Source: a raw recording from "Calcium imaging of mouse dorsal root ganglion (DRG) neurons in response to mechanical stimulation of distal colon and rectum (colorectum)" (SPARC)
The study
The authors remove mouse colorectum with its spinal nerves and T12 to S1 DRGs still attached, keep them in 32–34°C Krebs solution, stimulate the colorectum mechanically and then chemically, and image whole ganglia to find which neurons respond and where they lie.

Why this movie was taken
It is one of many recordings, here the L6 DRG of a male mouse (22.8 weeks, zymosan group). The file name suggests graded colorectal distension (15 to 60 mmHg); onset times are not recorded. VGLUT2-Cre neurons express the calcium sensor GCaMP6f (brighter when calcium rises). Only a small share of a ganglion's neurons serve the colon. Top: widefield fluorescence, reduced in size. Bottom: the same field, aligned, showing each spot's rise over its baseline relative to its surroundings (black none, white 9%), lightly smoothed. This panel hides field-wide changes; focus shifts, movement or debris can light it up, and rings or crescents during tissue shifts are probably dust. 175 frames cover about 35 s (timing inferred from this mouse's other recordings); one frame in 12 was kept, so brief events can be missed. Scale unknown.

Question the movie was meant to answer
Do any neurons in this ganglion change their calcium signal during the colorectal stimulus, and if so, which and when?

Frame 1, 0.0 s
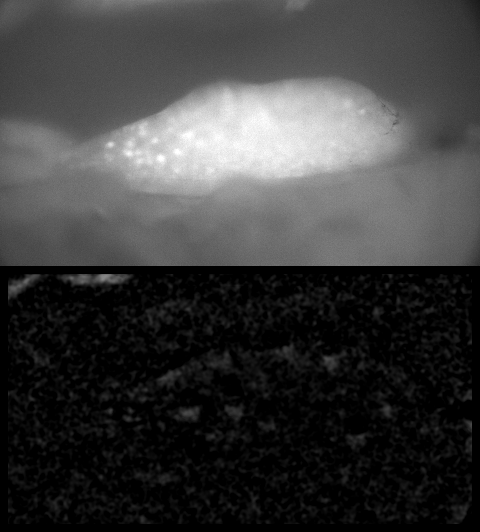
The L6 ganglion holds the cell bodies of sensory neurons, each sending one axon branch to the periphery and another to the spinal cord. A few of these neurons should innervate the colorectum, mainly through the pelvic nerve at this level. When distension stretches the gut wall, mechanically gated channels in their endings depolarise the terminal. Spikes then travel to the ganglion and invade the soma, where voltage-gated calcium channels open and GCaMP6f brightens. DRG somata receive almost no synapses, so a response here mostly reports what the peripheral ending felt. Graded pressure can separate low- from high-threshold afferents, and zymosan, an inflammatory agent, may have sensitised them.

At this moment the ganglion looks quiet. Distinct round somata stand out near its tapered end, with a few at the opposite end, while the middle glows diffusely, probably from out-of-focus neurons and fibres. Those bright cells show resting fluorescence, which depends on expression, focus and resting calcium, so brightness alone does not mean firing. The rise-over-baseline panel shows only faint, broad patches in the ganglion and no sharply bounded, cell-sized rise. The strongest signal lies in tissue outside the ganglion, at the field's margin, and probably reflects movement.

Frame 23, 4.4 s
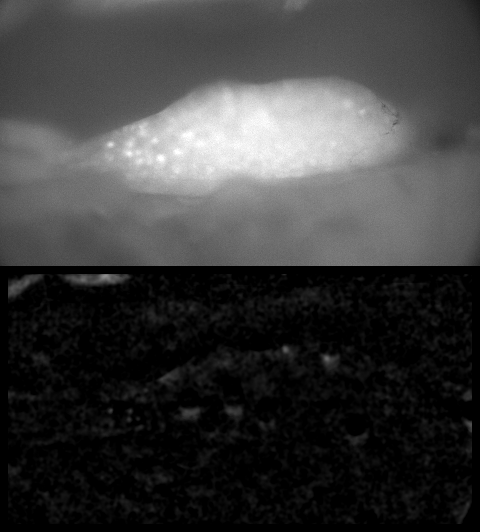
Some neurons already seem to be firing before any stimulus can be seen. A compact spot at the very edge of one long border peaks near 1.2 s at about 4% over baseline, falls to less than half by 3.6 s and partly recovers by 4.4 s. A second, just inside the border toward the blunt end, stands on a broad patch that is probably dust. Its small core roughly doubles by 1.6 s, then wavers between about 2.6 and 3.5%, while the patch beside it hardly changes. If these are somata, bursts of spikes would load them with calcium faster than pumps clear it, then let it fall back. A third, weaker spot near the blunt end is raised from the start and has lost about half its signal by 4.4 s.

The tissue holds still throughout, so displacement cannot produce these separate time courses. They are better read as ongoing activity, perhaps raised by zymosan inflammation; in an inflamed mouse, spontaneous calcium transients in DRG somata stopped when the nerve was blocked (PMC11017743). The bright tapered-end somata show only faint, steady flecks. Most of the ganglion stays quiet, as expected if few neurons serve the colon.

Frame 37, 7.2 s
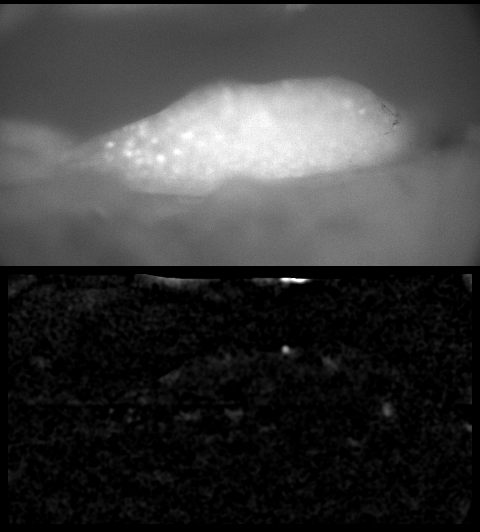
The colon is probably being distended now, and the border neuron answers. The preparation begins to creep at 5.2 to 5.4 s, as it does at this moment in other distension recordings of the series. The published version of this assay uses 5 s steps of 15, 30, 45 and 60 mmHg (PMC6513768), so this is probably the first step. The border cell was already active, but its calcium climbs from about 2.5% at 4.4 s to nearly 5% at 6.2 s, with the steepest part just after movement starts. It is still about 4.4% at 7.2 s. That fits a stretch-sensitive ending with a low threshold, added to ongoing firing.

The blunt-end spot, nearly gone by 5.4 s, brightens again from 5.6 s to a peak at 7.2 s. It may be a second responder, although it lies near dark debris and the tissue is moving. The core just inside the border loses half its signal between 4.8 and 7.2 s, while the patch under it stays. Its decline begins about when the tissue starts to move, so that neuron's ongoing firing is probably subsiding rather than being driven by stretch.

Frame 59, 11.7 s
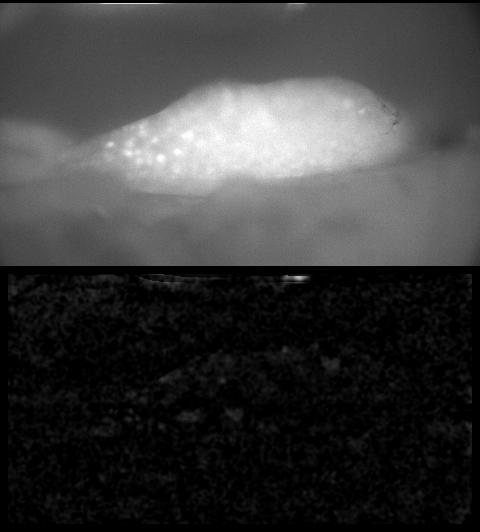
The border neuron's calcium holds while the colon is probably still distended, then falls when the stretch is released. Its compact rise stays near 4% until 10.3 s, when the displaced tissue springs part-way back after about 5 s. The signal then drops by more than half within a second, to a faint remnant at 11.5 to 11.7 s. Sustained spiking during the step, followed by pumps and mitochondria clearing calcium, explains this better than motion, since the fall lags the tissue's return.

A third soma, deeper in the ganglion, joins late. It is visible by 7.6 s, about 2 s after the step began, peaks near 9.3 s at about 2%, and falls to about half by 10.9 s. The tissue hardly moves further while it rises, and the nearby dust crescents stay fixed, so calcium entry is the better reading. A delayed build-up could reflect few spikes per second or a slowly recruited ending. A weak remnant persists to 11.7 s.

The blunt-end candidate fades earlier, mostly by 9.7 s, while the tissue is still displaced. It could be a rapidly adapting afferent, but a local shift remains possible. Most neurons show no clear response.

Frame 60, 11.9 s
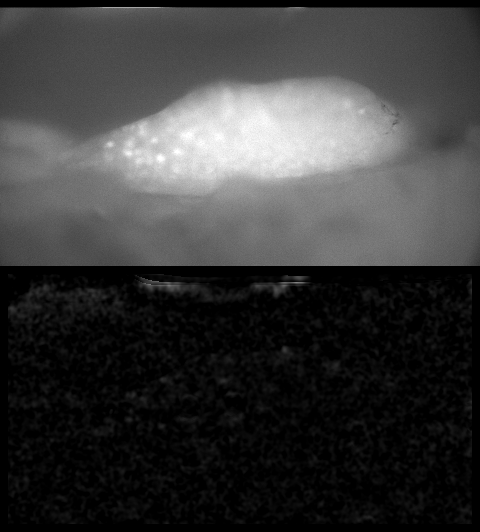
The colon is probably being distended again, about 1.4 s after the first step ended, but no neuron has yet answered over this 0.2 s. The preparation shifts abruptly, more than twice as far from its starting position as a moment ago. The timing matches the second pressure step in other distension recordings of the series, presumably 30 mmHg. An active gut contraction is less likely, because the published bath for this assay contained nifedipine, which blocks the calcium channels smooth muscle needs (PMC6513768).

Several broad, faint patches inside the ganglion, including the one just inside the border, dim together, and some shrink to thin arcs. GCaMP6f in a soma usually takes longer than this to fade, and separate neurons would rarely stop in unison, so these patches are shift effects rather than firing. The border neuron keeps a faint, compact remnant, little changed from 11.7 s, which fits calcium still being cleared or a little residual firing. An afferent needs time to fire and load its soma with calcium, so an answer to this step would appear later.

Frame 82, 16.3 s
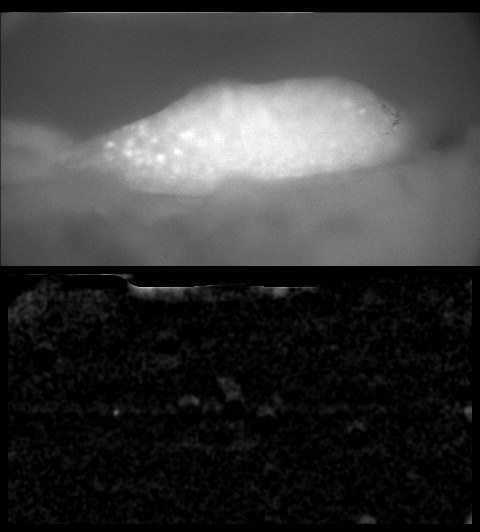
The border neuron fires again to what is probably the second distension step. Its calcium jumps from a faint remnant to about 3.7% by 12.7 s, within a second of the tissue being tugged. It stays high through 14.1 s, then decays by more than 80% before 16.3 s. The tissue stays displaced by the same amount throughout, so the pressure is probably still held and the ending appears to adapt. During the first step it sustained its signal until release, so the second response is the shorter one. This repeat at the same site, after both onsets, makes it the best stimulus-linked candidate so far.

A second neuron brightens slowly among the tapered-end somata. It is barely detectable at 12.7 s, clear by 13.3 s, strongest around 15.3 to 15.5 s at about 3% and weaker by 16.3 s. Its slow rise during steady displacement, without matching rises in neighbouring somata, favours calcium entry over shift. It might be an afferent recruited as the stretch is held, or one firing spontaneously; it lies on a faint image-wide band, so some caution is needed. The deeper soma may also stay raised, but a displaced dust patch now touches it.

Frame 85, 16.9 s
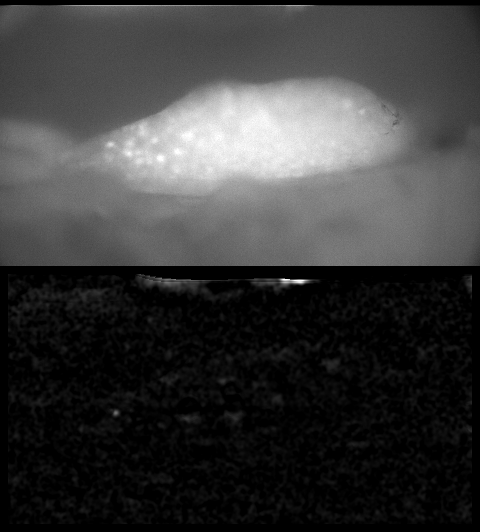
The second distension step probably ends here, and the tapered-end neuron keeps its calcium raised while the tissue moves back. From 16.5 to 16.9 s the displacement falls by more than half after a hold of nearly 5 s, and the paired crescents collapse and reappear faintly on their opposite sides. The faint image-wide band disappears too. Yet this cell's small, sharp rise stays in the same place at about the same strength. A signal created by displacement or by the band should have faded or reversed with them, so calcium entry is the better reading, although leakage beside the bright soma is not fully excluded.

If its ending were driven by the stretch, its calcium should now begin to fall; 0.6 s is too short to tell. The border neuron stays near background, having already declined during the hold, and shows no new burst on release, unlike after the stretch began near 11.9 s.

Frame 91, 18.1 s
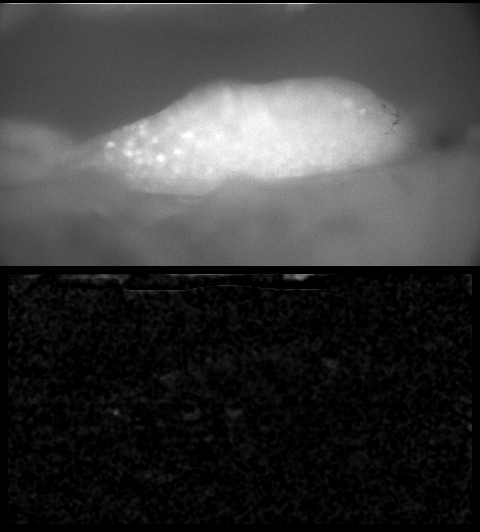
The tapered-end neuron loses only part of its calcium in the pause between distensions, so it has probably slowed rather than stopped. Its compact rise drops by about a third between 16.9 and 17.3 s, then holds near 1.7% through 18.1 s, more than a second after the tissue relaxed. In a saline-treated mouse from this series, stretch-driven neurons lost most of their signal within such a pause. A plateau here therefore suggests that low-rate firing continues without the stretch. Faint flecks beside the cell around 17.3 to 17.5 s show that some alignment error contributes, so the exact decay is unreliable.

The tissue stays close to rest through 18.1 s. The crescents dim in that last frame only because the panel is smoothed over time. The border neuron shows no new compact burst, and the deeper soma fades to near background. The faint, broad patches along the ganglion's edge are displacement effects, and no other neuron is clearly recruited.

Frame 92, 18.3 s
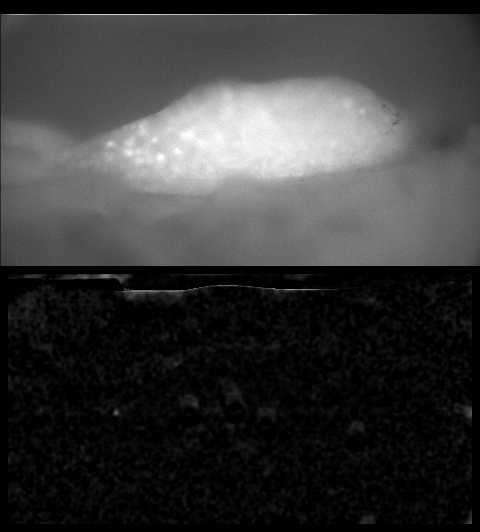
A third distension step probably begins over this 0.2 s, and no new neuron clearly responds yet. The ganglion and surrounding tissue jump several times farther from rest than a moment ago. The step presumably raises the pressure again, to about 45 mmHg in the published sequence (PMC6513768), though pressure itself is not visible. The crescents flip to their opposite sides, as expected when moving tissue passes behind dust fixed in the optics. Several broad, faint patches appear in the same instant, including one near the blunt end, so displacement explains them better than several somata firing together.

The tapered-end neuron keeps its small, compact rise in place, perhaps slightly sharper than at 18.1 s. Fixed dust would have moved relative to the tissue, so the signal belongs to the tissue, most likely to a soma that is still firing at a low rate. Its slight sharpening is too small to call a new burst. The border neuron shows no compact rise, so this stretch has not yet evoked the response that followed the one near 11.9 s.

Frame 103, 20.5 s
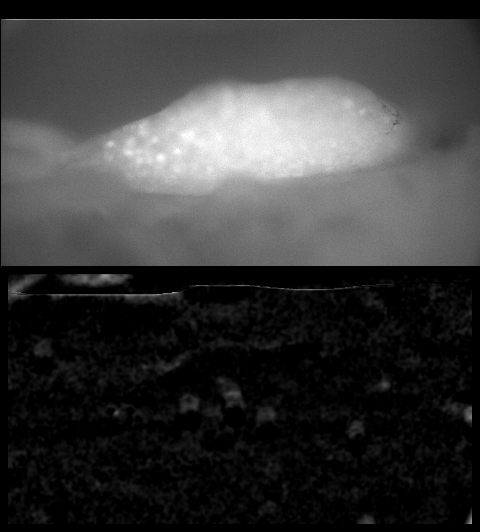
A neuron close to the blunt tip may be responding while the third distension is held. It shows no compact rise through 19.7 s, then a faint patch at 20.1 s and a brighter, cell-sized spot of about 2% at 20.5 s. The large shift came by 18.7 s and the tissue has only crept since, so one jolt does not explain a delay of about 2 s. It could be a higher-threshold afferent recruited late, or a spontaneous burst. It lies beside dark debris and has been bright for only a few frames, so caution is needed.

The tapered-end soma holds its rise near 2% from 18.5 to 20.1 s, slightly lower by 20.5 s. The ganglion has lost a little focus, and dark rims and rings now flank its neighbours. They dim or stay flat while this one spot stays bright, so blur alone is a poor explanation; continued firing is likelier. The deeper soma may also be raised from about 19 to 20 s, but it touches a displaced dust patch. The border neuron shows no clear new burst, so this larger stretch has not reproduced its response after 11.9 s.

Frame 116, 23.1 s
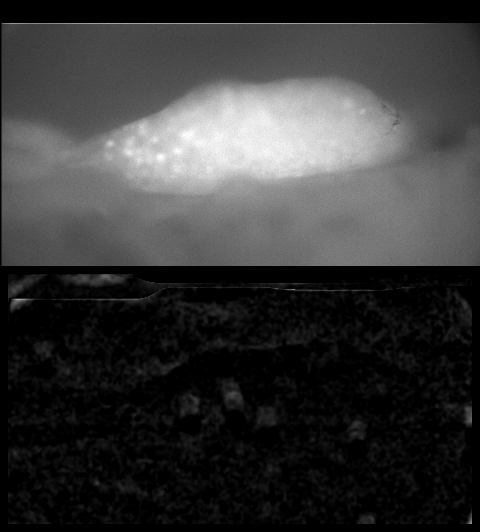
The few raised neurons all decline although the colon is probably still distended. The cell near the blunt tip dims by 20.9 s and is close to background by 21.5 s, so its rise lasted only about a second. The broad dust patches persist throughout, so gross displacement does not explain its loss. A brief burst followed by calcium clearance would fit, perhaps from a rapidly adapting ending. However, one short rise beside dark debris is weak evidence, and its failure to last argues against a sustained, later-recruited afferent.

The tapered-end soma sinks steadily, from about 1.7% at 20.5 s to near background by 23.1 s. Its firing has probably stopped and its calcium is being cleared. Over the same time the tissue creeps farther from rest and the somata blur slightly more, so loss of focus may exaggerate the fall. The deeper soma also loses most of its signal by about 22 s.

The border neuron shows no new burst. The displacement lasts to the end, so stretch is not visibly sustaining firing in any candidate.

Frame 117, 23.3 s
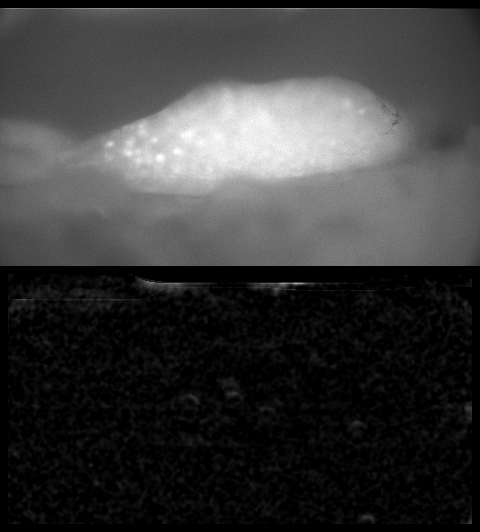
No neuron clearly joins in over this 0.2 s; the third distension is probably released. The preparation springs back most of the way after a hold of about 5 s, the length of a pressure step in this assay (PMC6513768). The fast recoil fits pressure being switched off better than slow relaxation of the gut wall, though pressure cannot be seen here.

The broad patches inside the ganglion and their dark partners collapse together into thin arcs, and the faint streak along the ganglion's edge vanishes with them. GCaMP6f in several somata would rarely fade this fast and in unison, so this supports the earlier reading of dust and displacement rather than firing.

With the tissue better aligned, the border neuron, the tapered-end soma and the blunt-tip candidate all show no compact rise. Their calcium is therefore near baseline, not merely masked by the shift. No visible response has accompanied the unloading, but 0.2 s is too short to exclude a delayed one.

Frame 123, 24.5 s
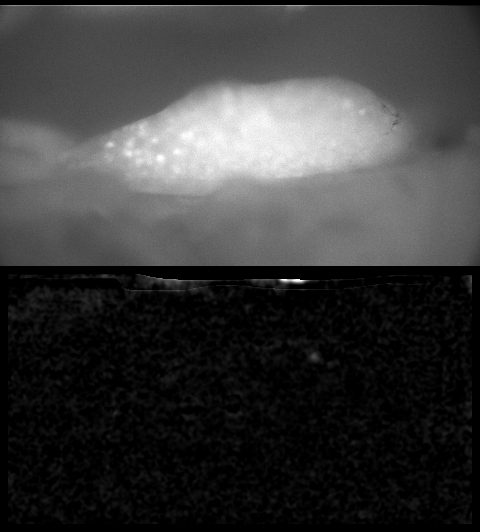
A neuron just inside the ganglion's long border, toward the blunt end, probably begins to fire in the pause after the third distension. It shows no clear compact rise at 23.3 s, a faint one at 23.5 s and a clear, small spot of about 2% from 23.7 s through 24.5 s. Between 23.5 and 24.3 s a dark partner beside it and crescents deeper in the ganglion show that shift contributes. By 24.5 s the crescents and a faint streak along the border have nearly vanished as the tissue realigns, yet the spot remains, at least as sharp. That favours calcium entry sustained by repeated spikes.

It is not the early candidate that was active before the first stretch: the two spots lie near each other but about two spot-widths apart. Its rise begins as the colon is unloaded, so stretch is not the obvious cause. Its ending may sense the release, or the cell may be firing spontaneously. The tapered-end soma shows at most a barely detectable rise, and the border and blunt-tip candidates stay quiet.

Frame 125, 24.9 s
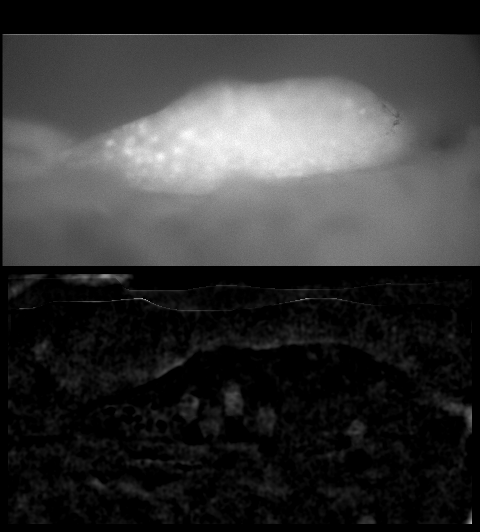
A fourth and much larger stretch probably begins, and this time the ganglion also moves out of focus, so neuronal calcium becomes hard to read. The tissue ends up about one and a half times as far from rest as in the third step, as expected if pressure rises to the top of the series, about 60 mmHg. The tapered-end somata blur in the fluorescence image, losing about 15% of their contrast, and turn into dark holes with faint rims in the rise panel. A halo along the ganglion's long border and the broad patches with dark partners strengthen together, which fits defocus and dust rather than many neurons firing at once.

The neuron just inside the border keeps its compact spot in place at 24.7 s, although the tissue has already begun to move, which supports a real soma signal. By 24.9 s it is almost lost. Blurring probably explains much of that drop, since resting somata near the blunt end fade too, so I cannot say its firing has stopped. No other neuron shows a convincing new rise, but weak responses could now be hidden.

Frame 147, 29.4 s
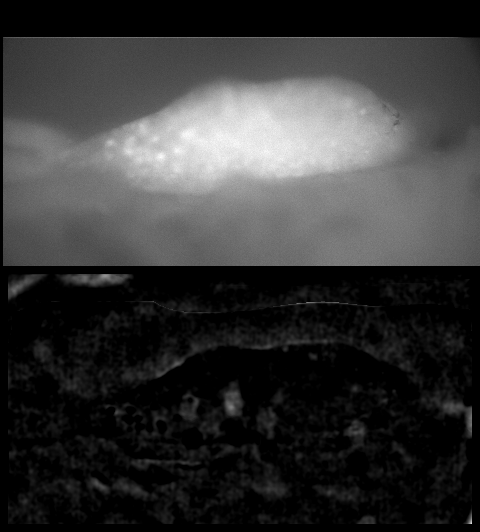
The colon is probably held at its highest pressure for this whole interval, yet no strong afferent response emerges. The ganglion stays tugged and out of focus, with the dark holes over the tapered-end somata, the halo and the broad patches changing little from 25.7 to 28.6 s. Most neurons can therefore be read only poorly.

A few weak rises build up late in the hold. Toward the blunt end, a faint cell-sized spot emerges around 27 s and reaches about 1.3% by 29.4 s. In the middle of the ganglion, inside a broad dust patch, a compact core brightens from about 28.6 to 29.4 s, while most of the patch does not. That selectivity favours calcium entry into somata, perhaps of afferents needing strong stretch, but the core's position on a patch makes it weak evidence. The tapered-end cell may also be starting to recover by 29.4 s.

The neuron just inside the border shows a faint spot that comes and goes, so low-rate firing there remains possible. The original border neuron shows only a slight rise late in the hold, hard to tell from the halo, so its earlier response is not clearly reproduced.

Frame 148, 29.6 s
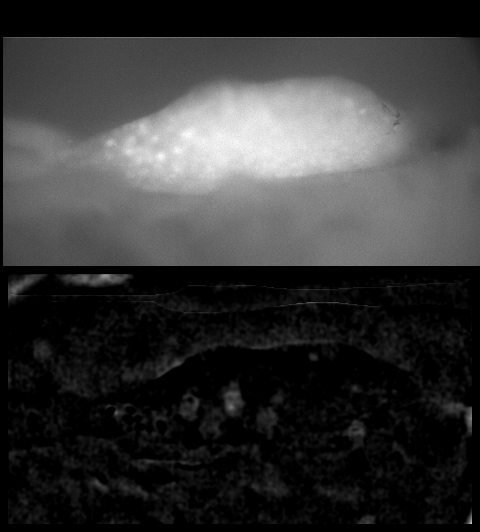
The tapered-end neuron seems to be rising again over this 0.2 s, while the colon is probably still distended. A small bright fleck among the dark holes lies where this cell fired before, and it strengthens although the tissue does not move. Defocus darkens its neighbours, so a spot that brightens among them is better read as calcium entry than as misalignment, though the surrounding rims make its size unreliable.

The candidate in the middle of the ganglion keeps its compact core, slightly dimmer. It has now lasted longer than a single-frame flicker, which would fit calcium lingering in a soma after spikes. It still sits on a broad dust patch, so its identity stays open. The faint spot toward the blunt end also persists.

The neuron just inside the border shows a faint, compact spot, a little stronger than at 29.4 s, so low-rate firing there remains possible. The original border neuron shows no clear burst. Even this large stretch is not visibly recruiting many afferents in this focal plane.

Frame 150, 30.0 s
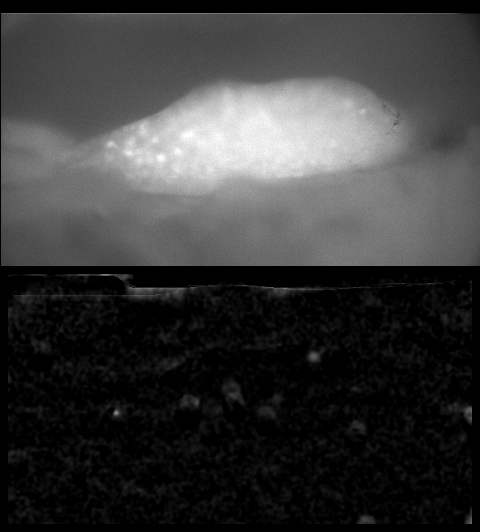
Two neurons come out of the fourth stretch with raised calcium, as the pressure is probably released and the ganglion moves back into focus. The cell just inside the border, toward the blunt end, sharpens from a faint spot into a clear rise of nearly 3% by 30.0 s, while the border halo beside it fades. Refocusing may simply unmask firing that continued through the hold, or the ending may be answering the release, as it seemed to after the spring-back near 23.3 s.

The tapered-end soma, at the site of the earlier responder, nearly doubles its rise while the dark holes and rims around its neighbours nearly vanish. Its climb began before the tissue moved, so release alone did not start it. That makes ongoing firing likely, although a small dark partner remains beside it and refocusing must add to the change.

The mid-ganglion core dims along with its broad patch and the neighbouring ones. It brightened selectively during a steady hold but vanished with the dust, so recruitment there stays unproven. The original border neuron shows no clear burst.

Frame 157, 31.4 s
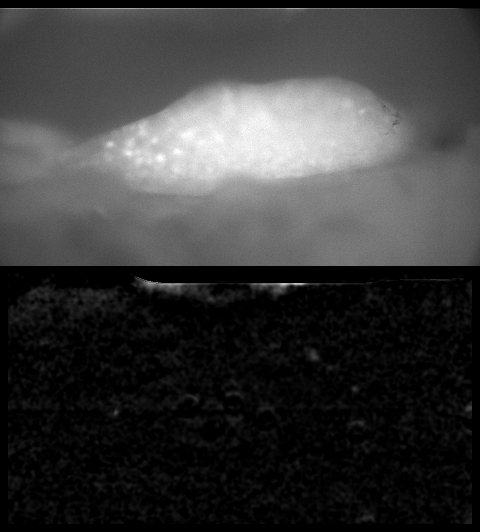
Both neurons that came out of the last stretch with raised calcium are now losing it, so their firing has probably slowed. The tapered-end cell dims first, falling by about half between 30.0 and 31.0 s, then levels off at about 1.5%. The cell just inside the border holds nearly 3% until about 31.0 s and has lost about a third by 31.4 s. Unequal, graded declines over about a second fit separate somata clearing calcium as spiking tails off. The inner cell's plateau outlasts the release by about a second, so its firing probably continued after the colon was unloaded.

The tissue also creeps back over the same time: broad patches, probably dust, thin into crescents. Improving alignment may therefore account for part of the fall, especially at the tapered end, beside a bright soma.

The faint spot toward the blunt end, seen late in the stretch, dips by 30.8 s and returns by 31.2 to 31.4 s. It is too weak to call a response, but it no longer needs stretch to appear. The original border neuron shows no new burst.

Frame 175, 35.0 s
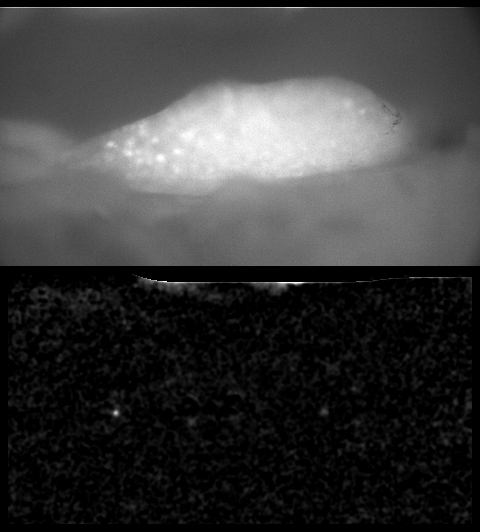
The tapered-end neuron fires again with the colon probably unloaded, so this activity looks spontaneous. Its calcium recovers to about 2% by 32.0 s, pauses, then climbs to a sharp, compact peak of about 4.5% around 33.8 to 34.4 s and is still high at 35.0 s. The tissue has been back near rest and almost still since the last stretch was released, and the dust crescents stay thin and nearly fixed. Neighbouring bright somata show no matching rises, so misalignment explains little. The fall around 30.5 s was only a lull. A slow build without a stimulus fits a rising rate of ongoing spikes, perhaps after zymosan sensitisation; a slow after-effect of the strong stretch cannot be excluded.

The cell just inside the border loses its remaining signal by about 32.6 s, fitting completed calcium clearance. The faint blunt-end spot strengthens to about 2% near 32.8 s and then lingers at a lower level to the end, so it is probably a real soma too. Another faint spot builds over the last three frames, too late to judge. The original border neuron stays silent.

